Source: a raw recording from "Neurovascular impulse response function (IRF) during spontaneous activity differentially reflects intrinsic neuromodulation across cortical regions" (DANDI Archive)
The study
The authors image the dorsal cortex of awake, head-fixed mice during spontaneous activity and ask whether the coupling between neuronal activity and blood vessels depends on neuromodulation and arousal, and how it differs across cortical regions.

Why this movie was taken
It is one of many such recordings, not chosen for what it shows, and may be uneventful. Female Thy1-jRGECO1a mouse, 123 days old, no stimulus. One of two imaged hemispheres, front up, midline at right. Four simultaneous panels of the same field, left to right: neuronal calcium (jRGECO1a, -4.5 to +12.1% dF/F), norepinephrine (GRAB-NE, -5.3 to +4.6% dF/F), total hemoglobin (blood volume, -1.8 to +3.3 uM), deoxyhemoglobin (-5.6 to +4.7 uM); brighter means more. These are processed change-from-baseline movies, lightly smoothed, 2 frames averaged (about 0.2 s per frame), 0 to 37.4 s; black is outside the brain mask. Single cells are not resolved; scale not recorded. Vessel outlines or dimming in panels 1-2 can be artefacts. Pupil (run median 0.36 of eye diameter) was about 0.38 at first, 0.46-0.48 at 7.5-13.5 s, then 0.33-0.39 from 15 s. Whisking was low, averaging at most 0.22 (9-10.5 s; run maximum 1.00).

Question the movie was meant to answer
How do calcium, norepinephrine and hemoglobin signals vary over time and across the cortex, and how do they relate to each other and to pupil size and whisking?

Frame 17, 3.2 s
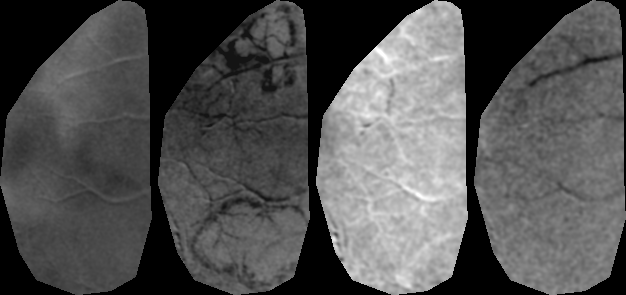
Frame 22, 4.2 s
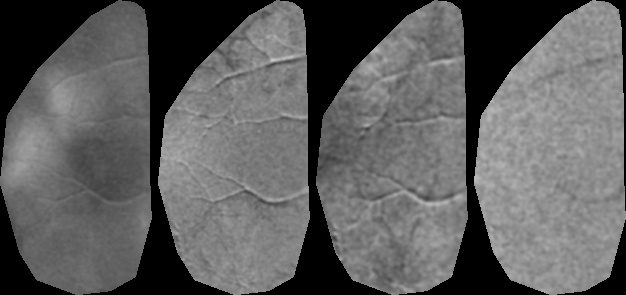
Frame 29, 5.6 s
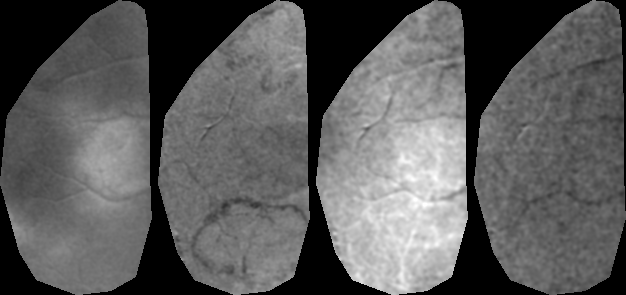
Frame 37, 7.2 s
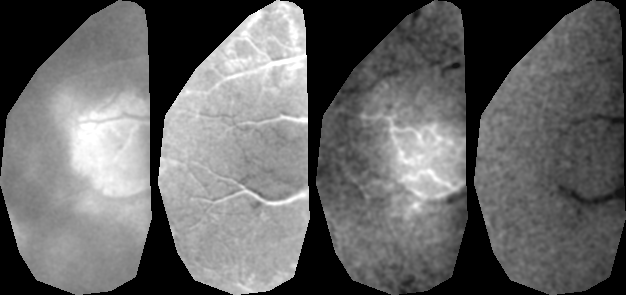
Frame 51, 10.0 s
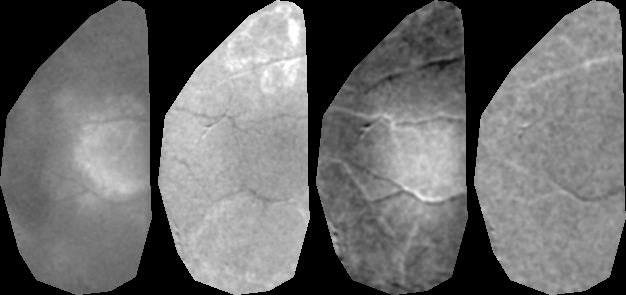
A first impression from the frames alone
During the aroused, active state only the medial area gains blood, while active surrounding cortex loses it. Frames: calcium rises hemisphere-wide (notes: above 10% medially, about 4% elsewhere, about 6% anterolaterally at 8.6 s), yet total hemoglobin outside the medial area falls to or below baseline at 7.2-9.6 s. Similar anterolateral calcium at 1-2 s was followed by strong filling. Inference: norepinephrine-driven constriction set against local dilation would sharpen the vascular response to the most active area. Blood diversion to the medial area, the falling phase of the shared vascular rhythm, or out-of-area calcium signal from scattered light could also explain it.

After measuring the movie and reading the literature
Active frontal cortex without added blood during arousal
When this mouse became alert, the whole imaged hemisphere became active, but blood volume rose strongly only in the most active medial patch and stayed near baseline elsewhere (slightly below it at the front), a pattern that earlier work has largely described and whose cause this clip cannot settle.

When the pupil widened at about 5-10 s, calcium rose over the whole imaged hemisphere, most strongly in a medial patch. In physical units the patch reached +8.4% calcium and +2.6 uM total hemoglobin at 7-10 s, while frontal, anterolateral and lateral cortex, at +2.3 to +3.7% calcium, averaged -0.5 to 0.0 uM. The first reader's contrast stands, for one event. 'Only the medial area gains, the rest loses' is too strong. Non-medial cortex averaged +0.08 uM, within its ordinary range; only the frontal pole was consistently below baseline. Blood volume was graded with calcium across the map, r = 0.94, and medial-only filling occurred in 0 of 2 large bursts in other mice.

The comparison with the earlier anterolateral event does not hold: blood volume then rose by 1.05-2.7 uM in all regions, including 1.7 uM in the medial area with little calcium.

The best description is local filling plus a shared component that moved down. Local filling is the secure part: a positive local slope in 6 of 6 movies. The shared drop is not general: it accompanied a wide pupil in 2 of 5 movies, both this mouse, and was reversed in three. Local slopes were 17-36% higher at wide pupil in four of five movies and 7% lower in one, so modest sharpening is neither shown nor excluded. Frontal cortex filled least in 10 of 10 windows from three mice, but its calcium was usually lowest too.

The cause is untested. Low volume outlasted one cycle of the 0.22 Hz rhythm. In another mouse, volume fell in all regions while calcium stayed at 5-10% and NE peaked, which fits constriction; in a third, a burst at wide pupil filled all non-frontal regions. The NE panel mirrors blood volume at nearly zero lag in 5 of 6 movies, and hemoglobin darkens green fluorescence, so incomplete correction is likely. Yet a pupil-linked part survives regression in 4 of 5 movies, and the sixth movie shows no mirror. Blood diversion is unlikely, because deoxyhemoglobin fell in the surround too.

The pattern is largely known. The dataset's abstract says calcium fails to predict hemodynamics at high arousal and invokes NE constriction; its full text was unavailable. The nearest opened paper, PMC11209646, reports frontal activation with negative hemodynamics and positive medial somatosensory hemodynamics during arousal. Whole-run fits against pupil, with rhythm phase controlled, and adrenergic blockade would decide the cause.

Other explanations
1. Norepinephrine constriction set against local dilation (first reader's inference): about 45% as a contributor, untested. For: after removing the part linearly tied to HbT in quiet periods, NE is raised 1.4-2.9% at 7-10 s in every region and follows pupil (r 0.74-0.87). A similar residual follows pupil at r 0.63-0.74 in 4 of 5 movies, 0.03 in the fifth. In rec_16123998 NE reached 5-8% while HbT fell under sustained high Ca, and there NE does not mirror HbT (r0 -0.60 to +0.35), so that NE rise is not an HbT artefact. Against: in 5 of 6 movies raw NE mirrors HbT at nearly zero lag, with HbT slightly ahead in several, also with a flat pupil here. In rec_16123978, however, NE led by 0.2 s in 5 of 7 regions, and the early spatial NE-HbT correlation here is only -0.30. Residual hemoglobin absorption would give a mirror; slow sensor decay could hide a lead. The NE panel alone cannot decide. Sharpening: local slopes were 17-36% higher at wide pupil in 4 of 5 movies (three mice) and 7% lower in the fifth, so a modest gain change is not excluded.

2. Falling phase of the shared rhythm alone, about 35%. For: size, synchrony. Against: duration, frontal bias.

3. Diversion (steal), about 5%. Against: HbR fell and estimated HbO rose in the surround; HbT falls also occur without a medial burst; in rec_16124039 surround and medial area filled together. Flow was not measured.

4. Out-of-area calcium is scatter: about 10% as the whole account, likely a contributor near the edge. For: Ca decays with distance, and over 5-11 s regional Ca correlates with medial at 0.68-0.93. Against: it plateaus near 3% far away; within-burst r is 0.13-0.58; at 10 s medial shows 5.4% while others are near 2%.

5. Low frontal vascular responsiveness: about 45% as contributor. For: lowest in 10 of 10 windows. Against: frontal Ca is usually lowest too.

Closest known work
Nearest opened: PMC11209646, wide-field voltage plus hemodynamics in awake mice. With pupil dilation or movement, voltage rises broadly including prefrontal/frontal-medial cortex, while hemodynamics rise in medial somatosensory cortex and correlate negatively in frontal areas; NE constriction is offered as a cause. Same: regional pattern and dissociation. Differs: voltage rather than calcium, no NE sensor, averages, no oxygen measurement. Left as new here: one event with calcium and deoxyhemoglobin, which is an added detail rather than a new phenomenon.

PMC4922613 (opened): hemodynamics as the sum of a local and a global component, the global one linked to pupil. Same: the decomposition used here. Differs: visual cortex, no neuronal sensor, and larger pupil went with more absorbance, the opposite sign to this clip.

Huo et al. 2014, PMC4131012 (attempted, not open): as described in PMC11209646, prefrontal blood volume fell during locomotion despite increased spiking.

Bekar et al. 2012, PMC3519408 (attempted, not open): its title says the locus coeruleus-norepinephrine network optimizes coupling of blood volume with oxygen demand; it may anticipate the 'sharpening' idea, but I did not read it.

PMC10592480 (opened): Thy1-jRGECO1a calcium with HbT; neural events followed by HbT increases in almost all regions, without comprehensive regional test.

PMC11177117 (opened): a matching four-colour design (jRGECO1a, GRAB-ACh, HbO/HbR); green fluorescence is darkened by hemoglobin and corrected using it. No NE result.

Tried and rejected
Blood steal: unlikely, since surround HbR fell and estimated HbO rose. Scatter as the sole source of surround calcium: unlikely, from plateau and timing. Saturation: too small in HbT and Ca to matter. The 1-2 s anterolateral event as a matched control: rejected because the early filling was mostly shared. Reading the NE panel directly as NE: not accepted, because of zero-lag mirroring in 5 of 6 movies. A general arousal-linked offset drop: not supported, 2 of 5 movies. 

Processing: the pattern could be altered but is unlikely to be created by two-frame averaging and smoothing (1-1.5 px), since the regions are tens of pixels wide; averaging does limit lags to 0.2 s. Clips were picked from the run half with most variable pupil, so arousal events are over-represented and no rate can be given. 'Gain' and 'loss' depend on the authors' unseen baseline, so a uniform offset could be a baseline or hemoglobin-conversion effect; the spatial contrast is not affected. Regions and windows were chosen after viewing the movie. 

One run failed on a numerical error and was repeated; a last search was refused.

